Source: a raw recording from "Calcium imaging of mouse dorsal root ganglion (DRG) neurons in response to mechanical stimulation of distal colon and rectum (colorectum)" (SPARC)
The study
The authors map which thoracolumbar and lumbosacral DRG neurons serve the distal colon and rectum (colorectum), and test their responses to mechanical and chemical stimuli. Colorectum, spinal nerves and DRGs are kept connected in warm Krebs solution (32–34°C).

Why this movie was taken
It is one of many recordings made to survey neurons across ganglia, animals and stimuli, not chosen for its content. It shows the T12 DRG of mouse 20200828, zymosan group (treatment details not given). VGLUT2 sensory neurons express GCaMP6f, brighter when calcium rises. The stimulus, inferred from the file name, is probably graded colorectal distension (15 to 60 mmHg); onset times are not recorded. Only a small share of a ganglion's neurons serve the colon. Left: widefield fluorescence, reduced in size. Right: same field, aligned, each spot's rise over baseline relative to its surroundings (black none, white 6%), lightly smoothed; it hides field-wide changes, and focus shifts, movement or debris can light it up. Rings or crescents there during shifts are probably dust. One frame in 7 of 1225 was kept (175), so brief events can be missed. No time stamps; complete recordings in this series last about 30 to 35 s. Scale unknown.

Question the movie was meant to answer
Do any neurons in this ganglion change their calcium during the stimulus, and if so, where and when?

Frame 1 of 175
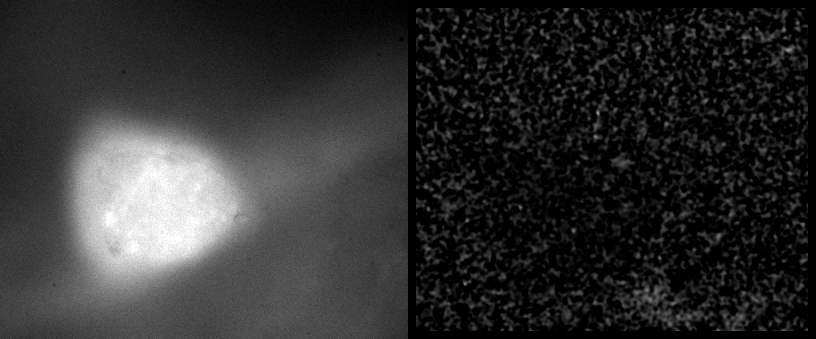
The T12 dorsal root ganglion holds the cell bodies of sensory neurons, each with one branch running to the body and another to the spinal cord. The ganglion is the bright, wedge-shaped mass, and its tapered end continues into a dimmer band that is probably the attached nerve. In other work, stretching the colorectum opens mechanosensitive channels in afferent endings. The resulting spikes travel up the nerve and can invade the soma, where voltage-gated channels admit calcium and GCaMP6f brightens. The probable graded distension therefore asks which of these neurons hear from the gut. Few should answer, because most T12 neurons are known to serve skin, muscle and other viscera. Zymosan can sensitize colorectal afferents, but one recording cannot show that.

At present the ganglion looks quiet. Its overall glow is resting GCaMP6f fluorescence blurred together from many depths, so most somata cannot be told apart. A few brighter spots away from the tapered end may be neurons with more indicator or higher resting calcium; brightness alone does not make them active. The change map shows only speckle within the ganglion, and its faint diffuse patches lie at the margin or outside it, where neuronal somata are not expected. This gives a resting reference, although the stimulus onset is unknown.

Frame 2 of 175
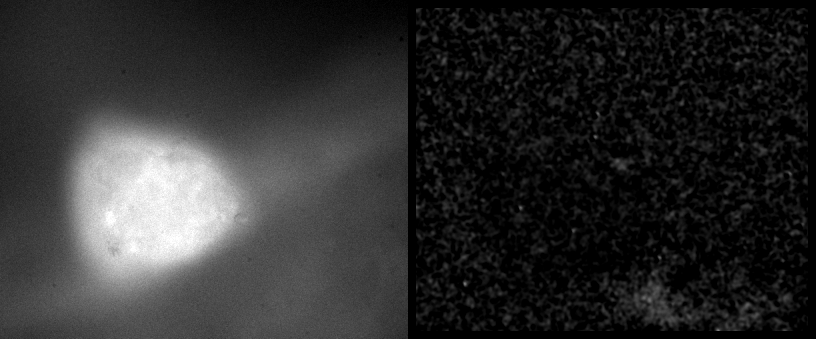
The ganglion's neurons stay at rest: no soma-sized spot within it rises above the speckle. If this recording has the usual length, about 0.2 s has passed. In other neurons GCaMP6f begins to brighten within tens of milliseconds of a spike burst, so a strongly firing soma in focus could already have started to show. Its absence suggests that no such burst reached a resolvable cell, but single spikes or deeper neurons could be missed.

The bright somata noted earlier keep their glow without a matching rise, which fits high indicator content or steady resting calcium better than new firing. The faint patch at the ganglion's margin near its tapered end, and the broader one in the tissue beyond it, were both present before. Their persistence without clear growth, and the broader patch's diffuse shape outside the ganglion, probably reflect slight tissue or focus drift. The silence cannot yet be read as insensitivity to distension, since the stimulus may not have begun.

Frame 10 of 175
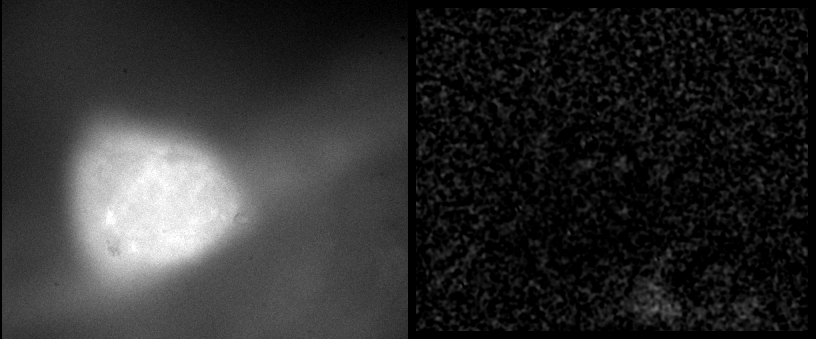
The colorectum is probably starting to fill, because the ganglion is pulled out of place with no clear neuronal response. Over roughly 1.5 s, if the recording has the usual length, the tissue stays still at first, begins to move about two thirds of the way through, and has reached a new position by the end. Fixed dust on the optics makes this movement clear. Another recording of what looks like this ganglion, at a different focus, shifts at the same point in the file, so a timed stimulus fits better than chance bath flow. The gut and nerve are attached, so distension could tug the ganglion, but no pressure was recorded.

A strong spike burst should give a localized GCaMP6f rise. Instead, two very faint patches hover near speckle level just inside the border nearer the nerve while the tissue moves. Weak calcium entry into a deep neuron could look like this, but shifting tissue texture is at least as likely. The brighter somata show no matching rise, and the broad patch outside the ganglion persists without steady growth.

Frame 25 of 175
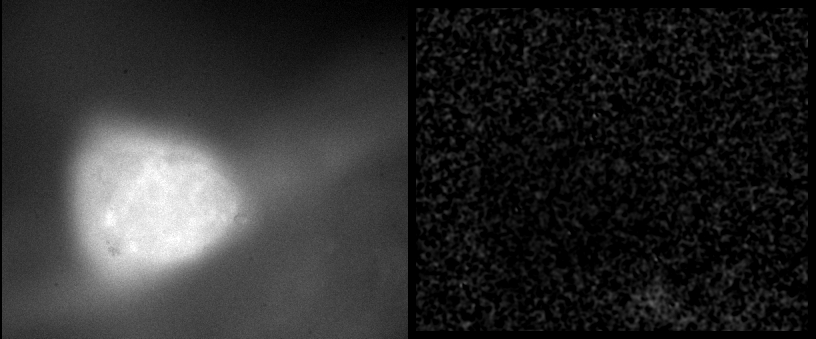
The ganglion's neurons stay at rest for roughly another 3 s, if the recording has the usual length, while the tissue is held in its new, pulled position. This is probably the first and lowest distension step: in earlier work with this kind of preparation, pressure was applied as 15, 30, 45 and 60 mmHg steps of 5 s each [PMC6513768]. A low-threshold afferent driven by such a held stretch should fire repeatedly, so its calcium should add up and keep GCaMP6f raised. In a recording from an L6 ganglion of this series, a neuron brightens and stays bright at this stage. Here no soma does, and the brighter ones keep a steady glow. Of the weak patches just inside the border, one leaves only a faint, intermittent trace that is lost by the end, which further weakens it as a responder.

The broad patch outside the ganglion wavers without a lasting rise, consistent with tissue or focus drift. Brief or deep activity could still be missed, but the resolvable somata show no response to gentle stretch.

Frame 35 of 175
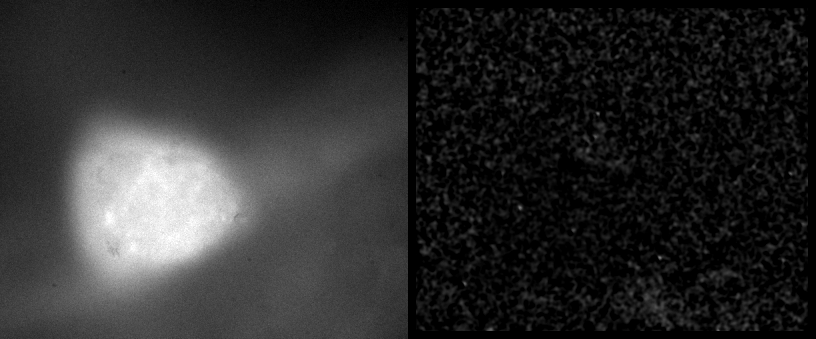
The pull on the ganglion is released, probably as the first distension step ends, and its neurons still show no convincing calcium response. Over roughly 2 s, if the recording has the usual length, the tissue first stays in its displaced position, then returns close to where it began, mostly within about 0.4 s. It was held away for a little over 4 s, near the 5 s used for each step in earlier work [PMC6513768].

After the return, a faint curved band appears along the ganglion's border on the nerve side, clearest at the end, with pinpoint flecks elsewhere, including one beside a bright soma. A firing neuron should fill a rounded soma, whereas this band follows the tissue edge and the flecks are too small, so movement and dust are the likelier causes. The brighter somata hold their glow. An afferent excited by removal of stretch would have begun to brighten here; none of the resolvable cells does.

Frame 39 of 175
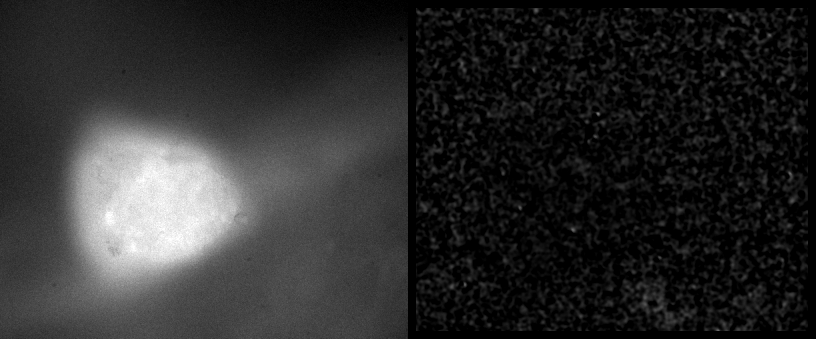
The ganglion's neurons remain near rest for roughly another 0.7 s, if the recording has the usual length, while the tissue sits close to its starting position, probably in the pause after the first distension step. The curved band on the nerve-side border does not become a soma: it weakens and is essentially lost within about 0.4 s. GCaMP6f could also decay that fast after a short burst, so timing alone does not exclude firing. However, the band never rounds up into a cell body, and it followed the tissue's return, so movement remains the better explanation.

The pinpoint flecks on that border stay in place, while the one beside the bright soma dims and another inside the ganglion stays tiny. Calcium entering a spiking neuron should brighten most of its soma, so these are probably dust or fine texture displaced by the shift. The bright somata show no matching rise. If the first step is over, no resolvable cell here answered it or its release.

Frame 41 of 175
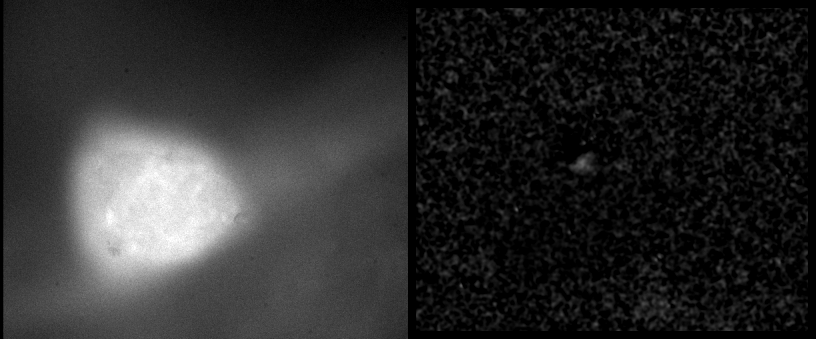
The ganglion is pulled again, and further than before, probably as the second distension step begins; a compact bright patch that appears at the same moment is better explained by movement than by firing. The tissue starts to shift as the patch appears, and both are larger about 0.2 s later, if the recording has the usual length. The patch lies well inside the ganglion toward its nerve-side border, next to a dark strand on the ganglion's surface. It brightens by about 4%, but an area beside it darkens by 3 to 4%, and that dark partner changes sides between the two moments. Calcium filling a soma would add light without taking it from a neighbour, and averaged over the whole site the change is only about a tenth of the patch's. A strand swinging as the tissue is tugged would do this.

A short onset burst in a rapidly adapting afferent, mixed with this movement, cannot be fully excluded. The rest of the ganglion, including the bright somata, shows no matching rise.

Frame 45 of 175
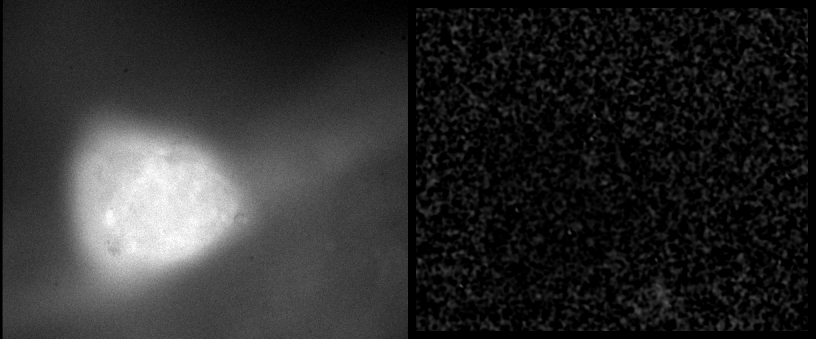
The tissue settles into its new position, and the patch on the nerve side dies away. It weakens stepwise, is only a trace after about 0.6 s, and is lost in the speckle by 0.8 s, if the recording has the usual length, while the ganglion stays pulled. A soma clearing calcium after a short burst would also fade like this. However, the dark area beside the patch fades with it, and the patch flattens to a narrow streak rather than dimming as a rounded cell. A surface strand that swings when the tissue is jerked and then comes to rest would lose both together, so the decay does not strengthen the case for firing.

If any neuron did fire, it was a brief discharge at the start of a step, as a rapidly adapting afferent might give, and not firing maintained by held stretch. No soma, including the bright ones, holds a rise, and the patch outside the ganglion merely persists.

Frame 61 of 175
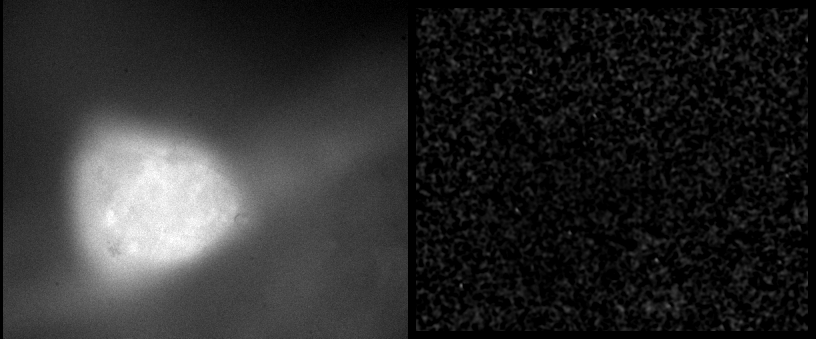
The ganglion's neurons stay quiet for roughly another 3 s, if the recording has the usual length, while the tissue is held in its second, larger displacement. This is probably the second distension step, when both low-threshold afferents and some high-threshold ones should be firing in ganglia that serve the gut. Afferents that keep responding while the gut is stretched should recharge their GCaMP6f signal and hold it up; no resolvable soma does, and the nerve-side site stays within the speckle. That argues against a sustained response there, and a patch seen only while the tissue was moving fits mechanical disturbance better than stretch coding.

The bright somata keep their steady glow. The few specks inside the ganglion remain pinpoint-sized and fixed, too small to be calcium filling a soma. The patch outside the ganglion weakens unevenly, which fits wavering tissue or focus better than firing. Higher pressures could yet recruit higher-threshold afferents.

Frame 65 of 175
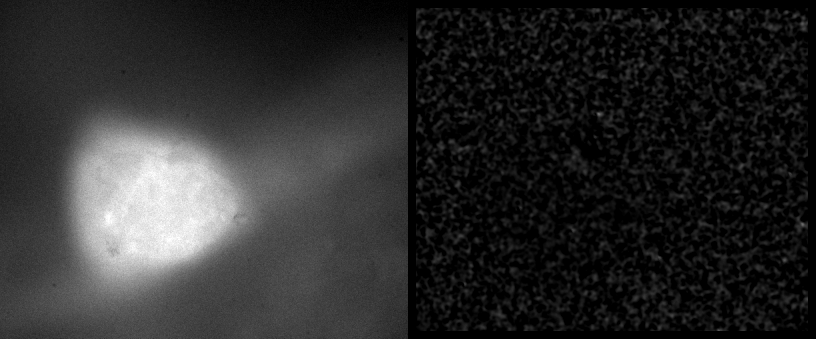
The pull on the ganglion is released at the end of this interval, probably as the second distension step ends, and no neuron clearly fires. After about 0.6 s more in the held position, the tissue returns nearly to its starting place within about 0.2 s, if the recording has the usual length. A very faint patch appears with the return, in roughly the same region as the earlier patch, and a dark area lies beside it.

This could be a weak burst in a deep neuron responding to loss of stretch. However, calcium entry into one soma should give a rise without a paired dark area, whereas a strand or uneven tissue swinging over the ganglion would give both. The earlier patch also came with a shift and a dark partner, and the same site now reacts to movement in the opposite direction, so it follows motion rather than stretch.

The bright somata do not join in, and the patch outside the ganglion fades toward the speckle, as expected of drift.

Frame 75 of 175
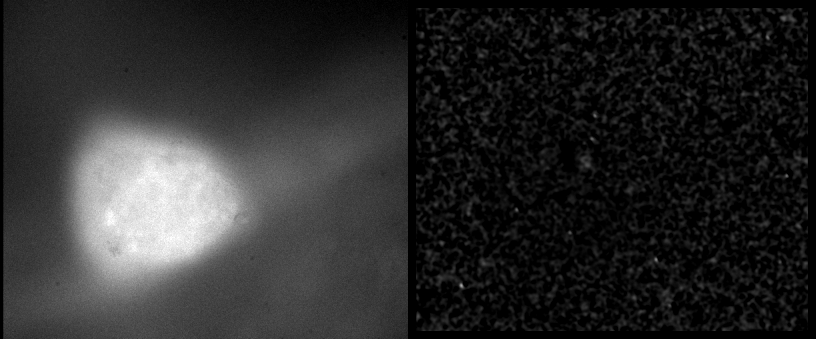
The ganglion rests near its starting position for about 1.5 s, and is then pulled again, further than in the two earlier steps, probably as the third distension step begins. No neuron clearly fires through either phase. If the recording has the usual length, the weak patch left by the last release spreads within about 0.4 s and is gone about half a second later; a compact one returns in the same region with the new pull, near the end.

A deep soma giving a short burst at each pressure change could recharge GCaMP6f at such moments. However, a burst should brighten the same rounded cell each time. Here the rise changes shape and place, lying above a dark area as the tissue settles after release and below or beside one when the pull begins. Reversing with the movement is what a swinging strand or sliding tissue would do, so movement explains the series better.

The bright somata stay steady and no other neuron joins, so there is still no sign of widespread or sustained afferent drive.

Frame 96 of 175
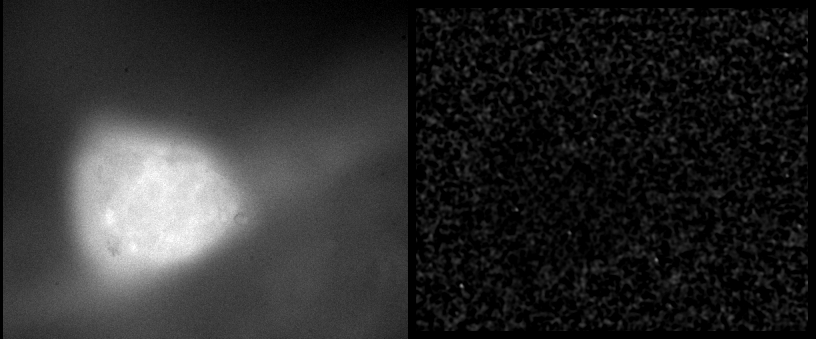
The ganglion's neurons stay quiet for roughly another 4 s, if the recording has the usual length, while the tissue is held in its third and so far largest displacement, probably the third distension step. The small patch that came with the pull is gone within about 0.8 s, and the site then stays at speckle level. In earlier work on lumbosacral ganglia, even high-threshold colorectal afferents answered pressures from 30 mmHg upward [PMC6513768], so a cell serving the gut would have good reason to fire now. Repeated firing should have recharged GCaMP6f for seconds, and no resolvable soma shows that.

The bright somata keep their glow. A faint band along the ganglion's border away from the nerve-side site follows the tissue edge and probably reflects its shift or tilt. A pinpoint fleck that flares briefly lies outside the ganglion, and those within it stay fixed and too small to be somata. The resolvable neurons here are probably not colorectal afferents driven by stretch, or remain below threshold.

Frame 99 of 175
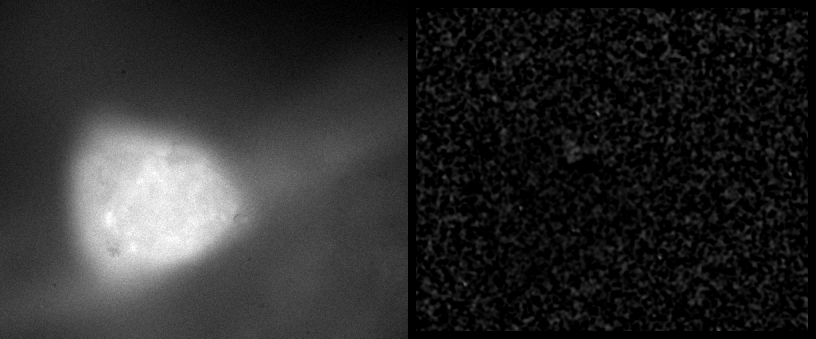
The pull on the ganglion is released, probably as the third distension step ends, and the nerve-side region brightens again without any neuron clearly firing. Over roughly 0.6 s, if the recording has the usual length, the tissue returns most of the way to its starting position. A faint, diffuse rise emerges as it begins to move, strengthens over the next 0.2 s and is still present at the end, slightly more compact. A deep neuron receiving a few spikes could brighten gradually like this.

However, a dark area opens just below the patch, the reverse of the arrangement when the pulls began. Calcium entry into one soma would not dim its neighbour, and it would not swap sides with the direction of movement. A dark strand or unevenly bright tissue carried back over the ganglion would do both, so movement caused by the stimulus is the likelier cause.

The bright somata show no matching rise, so there is no sign of afferents excited by the release.

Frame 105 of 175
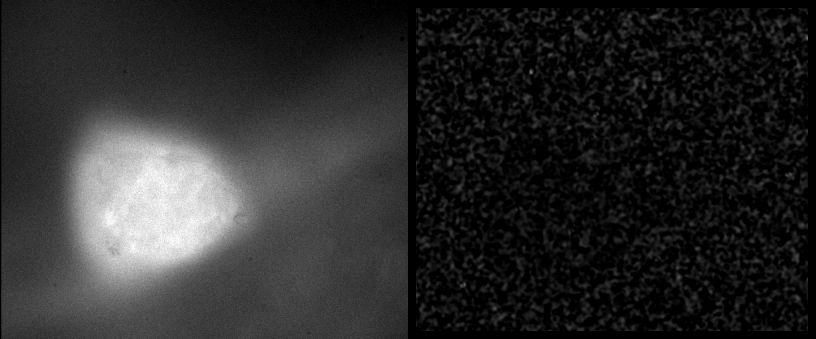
The ganglion falls quiet again over roughly 1.2 s, if the recording has the usual length, resting near its starting position, probably in the pause between distension steps; no neuron visibly takes up sustained firing. The nerve-side rise is already a trace after about 0.2 s and lost in the speckle by about 0.4 s; the faint hints that return later are no larger than the flicker around them. A soma clearing a few spikes' worth of calcium could drop below detection this quickly because the rise was so weak. However, large DRG somata often take longer to clear a burst in other work, and the dark area below the patch also becomes less distinct as the patch fades. Tissue settling back into position would remove both together, so movement remains the likelier cause.

The fixed pinpoint flecks dim at the end as the tissue begins to shift once more, as dust would. The bright somata show no matching rise, so no afferent here keeps firing after the stretch.

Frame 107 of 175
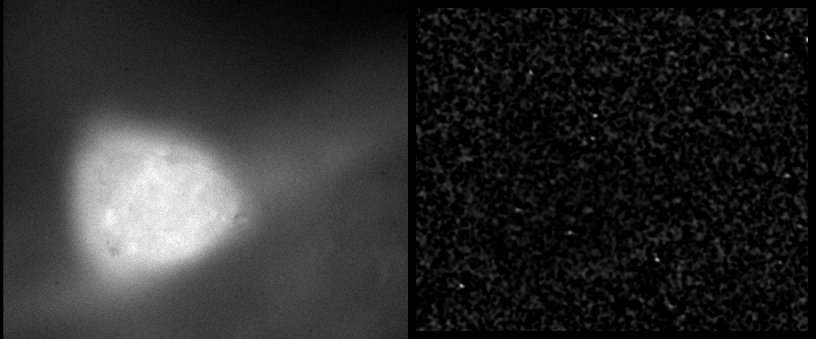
The ganglion is pulled abruptly and further than at any earlier step, about twice as far as in the first, probably as the fourth and highest distension step begins. The tissue reaches its new position within about 0.2 s, if the recording has the usual length. Four pulls of growing size, spaced evenly, match the graded 15 to 60 mmHg series inferred from the file name, which makes the movement a usable though indirect marker of the stimulus.

No neuron fires convincingly. A soft, soma-sized patch appears in the nerve-side region exactly with the jerk and is lost in the speckle about 0.2 s later, with a dark area above and beside it as deep as the patch is bright. A weak burst could briefly lift GCaMP6f, but clearing calcium from a large soma this fast would be unusual, so the swinging surface strand is again the better reading.

Pinpoint flecks sharpen both inside and outside the ganglion with the same slip, and stay lit after the patch goes, as displaced dust would. The bright somata add no rise.

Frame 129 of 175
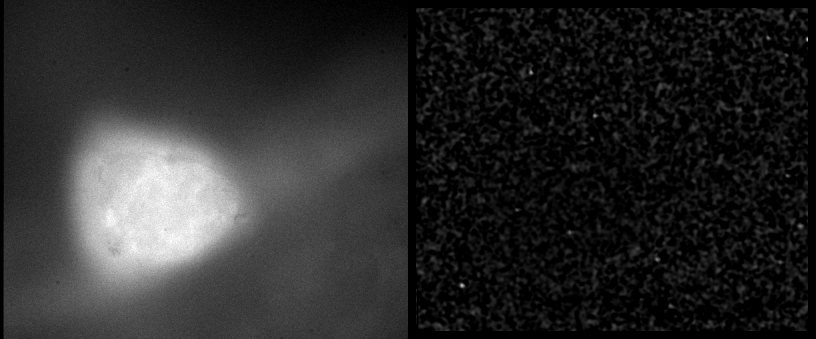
The ganglion's neurons do not answer what is probably the highest pressure, held for roughly another 4 s if the recording has the usual length. The tissue stays in its largest displacement throughout. The nerve-side region flickers once more in the first moments, again with a dark partner, and then stays at speckle level; the bright somata keep their glow. The flecks near and beyond the border stay fixed and pinpoint-sized, and a faint brightening along the ganglion's far edge follows the edge, so none of these is a soma loading calcium. An afferent firing throughout held stretch should keep GCaMP6f raised for seconds. No resolvable cell rises and holds by as much as 1%, whereas the responding L6 neuron in another recording of this series held 5 to 10%.

This silence does not show that T12 lacks colorectal neurons. Tracing places most mouse colorectal afferents in T13-L1 and L5-S1, and a mucosal class responds to luminal flow instead of distension [PMC6513768]. Such cells, or responders below the focal plane, would look just like this.

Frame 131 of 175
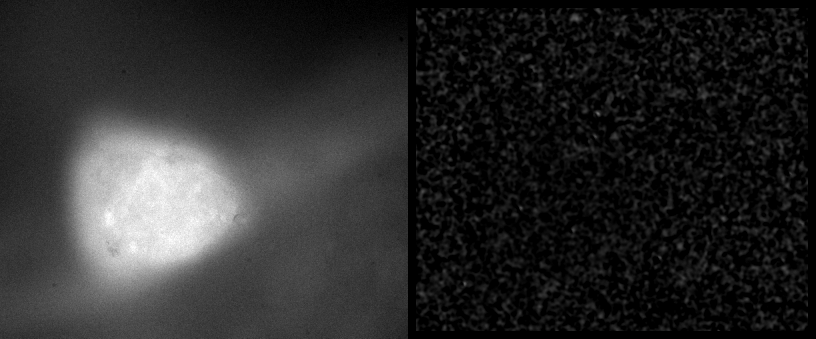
The pull on the ganglion is released, probably as the highest distension step ends, and its neurons stay at rest over roughly the next 0.4 s, if the recording has the usual length. The tissue returns almost to its starting position, mostly within the first 0.2 s, and small dark specks shift against the bright somata, as dust on the optics would and particles in the tissue would not. The pinpoint flecks inside and outside the ganglion nearly all fade to speckle level with the same slip. Somata clearing calcium would not all dim together with a movement, so this strengthens the reading of those flecks as dust exposed by displacement.

The nerve-side region shows no rise despite the largest release, so not every movement lights it up; the surface strand may need a particular direction or jerk to swing, and weak firing there is not fully excluded. The bright somata keep their glow. No afferent brightens at once with the loss of stretch, although this interval is too short to exclude a delayed response.

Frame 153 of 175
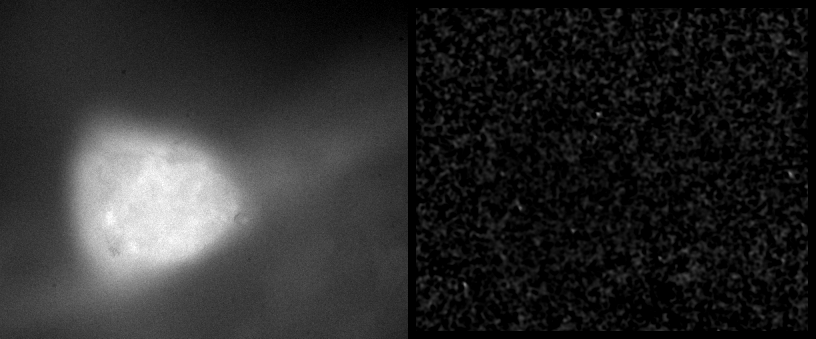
A different neuron probably fires a short burst soon after the highest distension step is released, now the best candidate in this recording. Near the ganglion's border, beside the lower bright soma and away from the nerve-side site, a compact, soma-sized GCaMP6f rise is visible within about 0.8 s, reaches about 2% by about 1.3 s, and fades in place to a trace by about 2 s and into the speckle by about 2.8 s, if the recording has the usual length. Calcium entering with a few spikes and then being pumped out and buffered would rise and fall this way.

Unlike the nerve-side patches, it stays rounded, has no clear dark partner, and peaks after the tissue has settled. It is weak, though, and lies in the blurred margin, so a local focus change remains possible.

This cell showed no rise during the four steps, so it does not encode held stretch. Recoil or contraction of the emptied gut could have excited it, or it may have fired spontaneously. Another recording of what looks like this ganglion, at a different focus, also shows a few compact rises shortly after its last step. The bright somata do not join, and the pinpoint flecks that return later are probably dust.

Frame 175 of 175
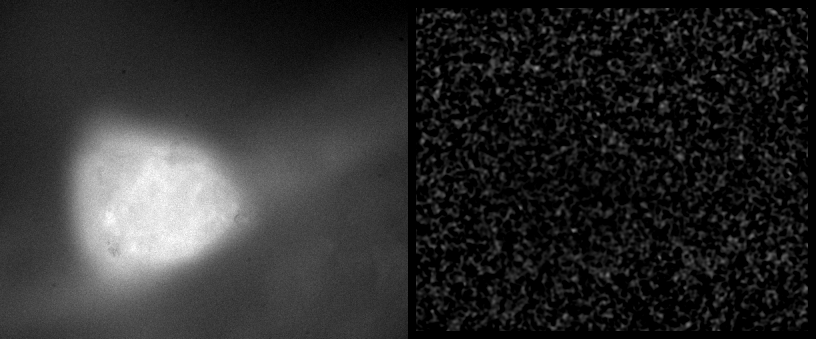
The ganglion's neurons end the recording at rest, with the tissue back at its starting position and no further pull. Over roughly the last 4 s, if the recording has the usual length, neither the border candidate nor the nerve-side region brightens convincingly again, and the bright somata stay steady. The stronger speckle at the very end covers tissue inside and outside the ganglion alike, so it is probably noise from less smoothing at the end of the file, not neurons firing together. The remaining flecks stay pinpoint-sized, as dust would.

Across the whole movie, the ganglion was displaced in four steps of growing size, probably the graded distension, and no resolvable neuron shows a sustained or growing calcium rise with them. The border cell's single weak rise, after the last release, remains the best candidate, but without a repeat it could be an after-response, spontaneous firing or a focus change; the nerve-side episodes are better explained by movement as pressure changed. This fits sparse colorectal input to T12, though deep, weakly firing or distension-insensitive afferents could be missed, and any effect of zymosan cannot be judged here.

